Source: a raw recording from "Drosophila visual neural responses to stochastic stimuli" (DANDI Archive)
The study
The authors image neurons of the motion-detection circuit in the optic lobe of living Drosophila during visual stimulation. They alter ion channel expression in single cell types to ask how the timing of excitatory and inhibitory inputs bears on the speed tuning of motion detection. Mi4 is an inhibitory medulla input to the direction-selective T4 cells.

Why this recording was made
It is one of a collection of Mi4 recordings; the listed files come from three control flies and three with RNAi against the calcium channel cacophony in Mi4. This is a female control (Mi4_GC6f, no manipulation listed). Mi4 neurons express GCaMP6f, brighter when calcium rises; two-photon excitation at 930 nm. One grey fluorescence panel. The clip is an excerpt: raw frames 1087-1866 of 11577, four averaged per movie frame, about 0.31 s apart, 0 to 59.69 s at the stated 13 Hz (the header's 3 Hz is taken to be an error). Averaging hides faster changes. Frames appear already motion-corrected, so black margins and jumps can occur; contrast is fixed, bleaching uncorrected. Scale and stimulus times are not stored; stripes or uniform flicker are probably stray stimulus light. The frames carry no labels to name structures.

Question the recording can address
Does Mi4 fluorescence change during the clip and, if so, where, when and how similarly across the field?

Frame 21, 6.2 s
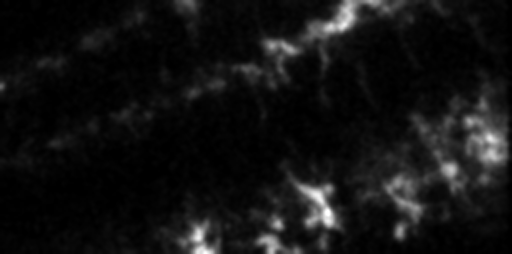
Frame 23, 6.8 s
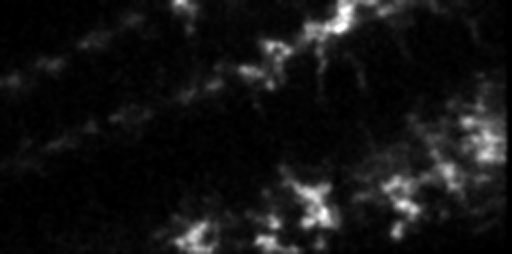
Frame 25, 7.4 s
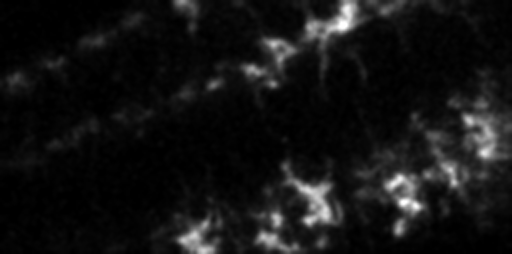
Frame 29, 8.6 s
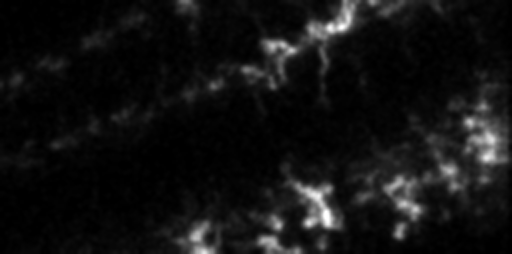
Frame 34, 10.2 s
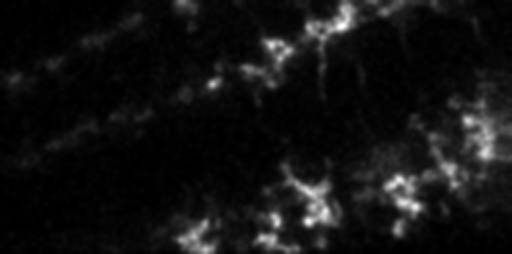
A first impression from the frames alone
Mi4 brightening leads brain displacement by about a second without a visible stimulus. Seen: at 4.6-5.2, 14.8-15.7 and 22.2-23.1 s many arbors brighten with outlines kept and the fork still armed. The redrawing that marks displacement follows at about 5.8-6.2, 16.0 and 23.7 s. No stray light is present. Established: in other work, active behaviour and octopamine raise Mi4 activity. Inference: an arousal or motor-preparation signal may reach an early visual inhibitory neuron before overt movement, rather than as feedback from it. Small postural movement that does not shift the focal plane could still come first, and so could a slight tilt.

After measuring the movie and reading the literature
Visual neurons brighten before the brain visibly shifts
In one fly, inhibitory visual neurons brightened about 0.6 to 1.5 seconds before six of seven large shifts of the brain, but whether this came before the animal's first movement, or from something it saw, could not be tested.

What cannot be tested comes first. The body was not filmed, there is no calcium-insensitive marker, and stimulus times are missing. So whether Mi4 leads movement, and why, is open. What can be counted is order within one fly: a blind detector found that 6 of 7 large brain displacements followed a Mi4 brightening by 0.6-1.5 s, and 6 of 7 brightenings were followed by one (p 0.005-0.010, thresholds chosen after seeing the data).

At 4.9 s the end of the arbor row jumps to 1.7 times baseline while a fork-shaped arbor keeps its brightness (0.98) and outline; the shape change starts at 5.8 s and is complete at 6.2 s. The other two bouts named by the first reader behave alike, and three later bouts, under stimulus light, show the same order.

Focus alone is an unlikely cause. Arbors gain unequally, almost none dim, and quiet windows lack the pattern; the same measure reaches z above 40 when displacement is visible. The rise is most simply calcium (inference).

Several measurements go against a clean lead. The margin left by motion correction changes one frame after the first rise, although it also jitters alone. In the second bout a tenth of the displacement coincides with the rise. The continuous cross-correlation barely exceeds its null and also has a hump at negative lags. One displacement, at 8.6 s, had no rise. So only a lead over large displacement is shown, and such displacement may be a late phase of a behaviour already under way. That is my preferred explanation, at about 45%.

A visual cause remains. Stray light appears at 26.8 s and is followed by a rise in several of the same arbors without displacement. The first bout resembles it (r 0.58); the later ones do not, but resemble each other.

Frame averaging blurs time by about 0.3 s and cannot create the longer leads. Motion correction could hide small early shifts, and a single plane cannot exclude slight tilt.

The other five movies do not show the effect. Only one has a strong displacement, too early to have a baseline; weak onsets give 5 of 7 positive changes, uninformative; one movie suggests motion first.

The source paper could not be opened. The nearest paper opened, PMC10168698, already reports a few components, one linked to the optic lobe, rising before walking, and warns of unseen preparatory movement. What is left as new is the Mi4 timing relative to brain shift, in a single fly. Filming the body at 13 Hz or faster with a red marker would decide it.

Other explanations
(a) Visual drive without detectable stray light: screen event, own legs, or eye movement. About 28%.
For: at 26.8 s stray light steps up (dark pixels 0.94, 2.78, 3.47) and row end and upper-left rise with fork displacement at most 0.2 (blobR up to 0.35); this is the one rise in 7 without a displacement; E1's pattern matches it (r 0.58) more than any other bout's.
Against: no light step at E1-E3, dark pixels creep up 0.1-0.5 with tissue brightness; E2-E6 do not match it (r -0.30 to 0.19).

(b) Arousal or motor preparation reaching Mi4 before any movement, as the reader proposed. About 12%.
For: the lead in 6 of 7; the OL-PLP-WED precedent.
Against: most regions there start at or after walk; E1 margin and E2 partial shift; different arbors lead in different bouts (row end in E1, mid cluster 2.5x in E5), not expected of one uniform signal.

(c) Tilt, focus or registration alone. About 10%.
For: E2's partial shift, no red marker; registration could follow brightness.
Against: fork gain 0.97-1.05 with outline kept in E1-E3, other arbors 1.1-1.9x, almost no dimming; the same measure reaches z above 40 when displacement is visible.

(d) Chance pairing. About 5%. Against: p 0.005-0.010, post hoc. For: weak continuous cross-correlation, one fly.

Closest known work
Nearest, opened: PMC10168698, whole-brain imaging around spontaneous walk. Most regions start at or after walk onset, but some, including the OL-PLP-WED component that links optic lobe to central brain, rise before it; the authors warn of undetected preparatory movement. Same: activity before detected movement, same caveat. Differs: filmed behaviour, Mi4 not resolved. Left as new: the timing in Mi4, in one fly, relative to brain shift and not to behaviour.

PMC9651947 (opened): shared gain of visual projection neurons weakly tied to walking; other cells, and no Mi4 in the passages read.
PMC6395010 (opened): global activity rises with walking; reports discharges in medulla columns and waves over the medulla, likely due to excitation light or intrinsic. Not tied to brain shift.
PMC13211874 (opened): octopamine modulates Lawf2 in active behaviour; no Mi4 state timing in the passages read.
Strother et al. 2018 PNAS: seen only as a reference, not opened; from memory the direct source on Mi4 and octopamine, a lead only.

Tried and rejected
Global brightness, whole-frame correlation and translation: frames are already motion-corrected, so translation alone is uninformative. The reader's 'no stray light' holds only until 26.5 s. Stripe index at the first rises is 0.26-0.55 against 0.43 (sd 0.10) before the light and 0.97 after. A shared stimulus schedule across flies was not supported: stray light steps at raw frames of about 1434 and 1255 (my arithmetic).

Corrected from my first draft: I wrote six of eight displacements, mixing two detectors; the single blind count is six of seven. I wrote that no other movie had a displacement; rec_15983334 has one at 2 s, excluded earlier by the detector's start frame.

One script failed and was rewritten. Searches for retinal movement and the source topic were refused for quota.

Averaging: four raw frames per movie frame blur timing by up to about 0.3 s, which cannot make a 0.6-1.5 s lead but leaves order within one frame unresolved. Registration could hide early in-plane motion, and brightness changes could themselves nudge it. A single plane cannot exclude small z motion. The 60 s excerpt limits N to 7; no projection was used. Contrast clipping touched at most 0.14% of pixels.

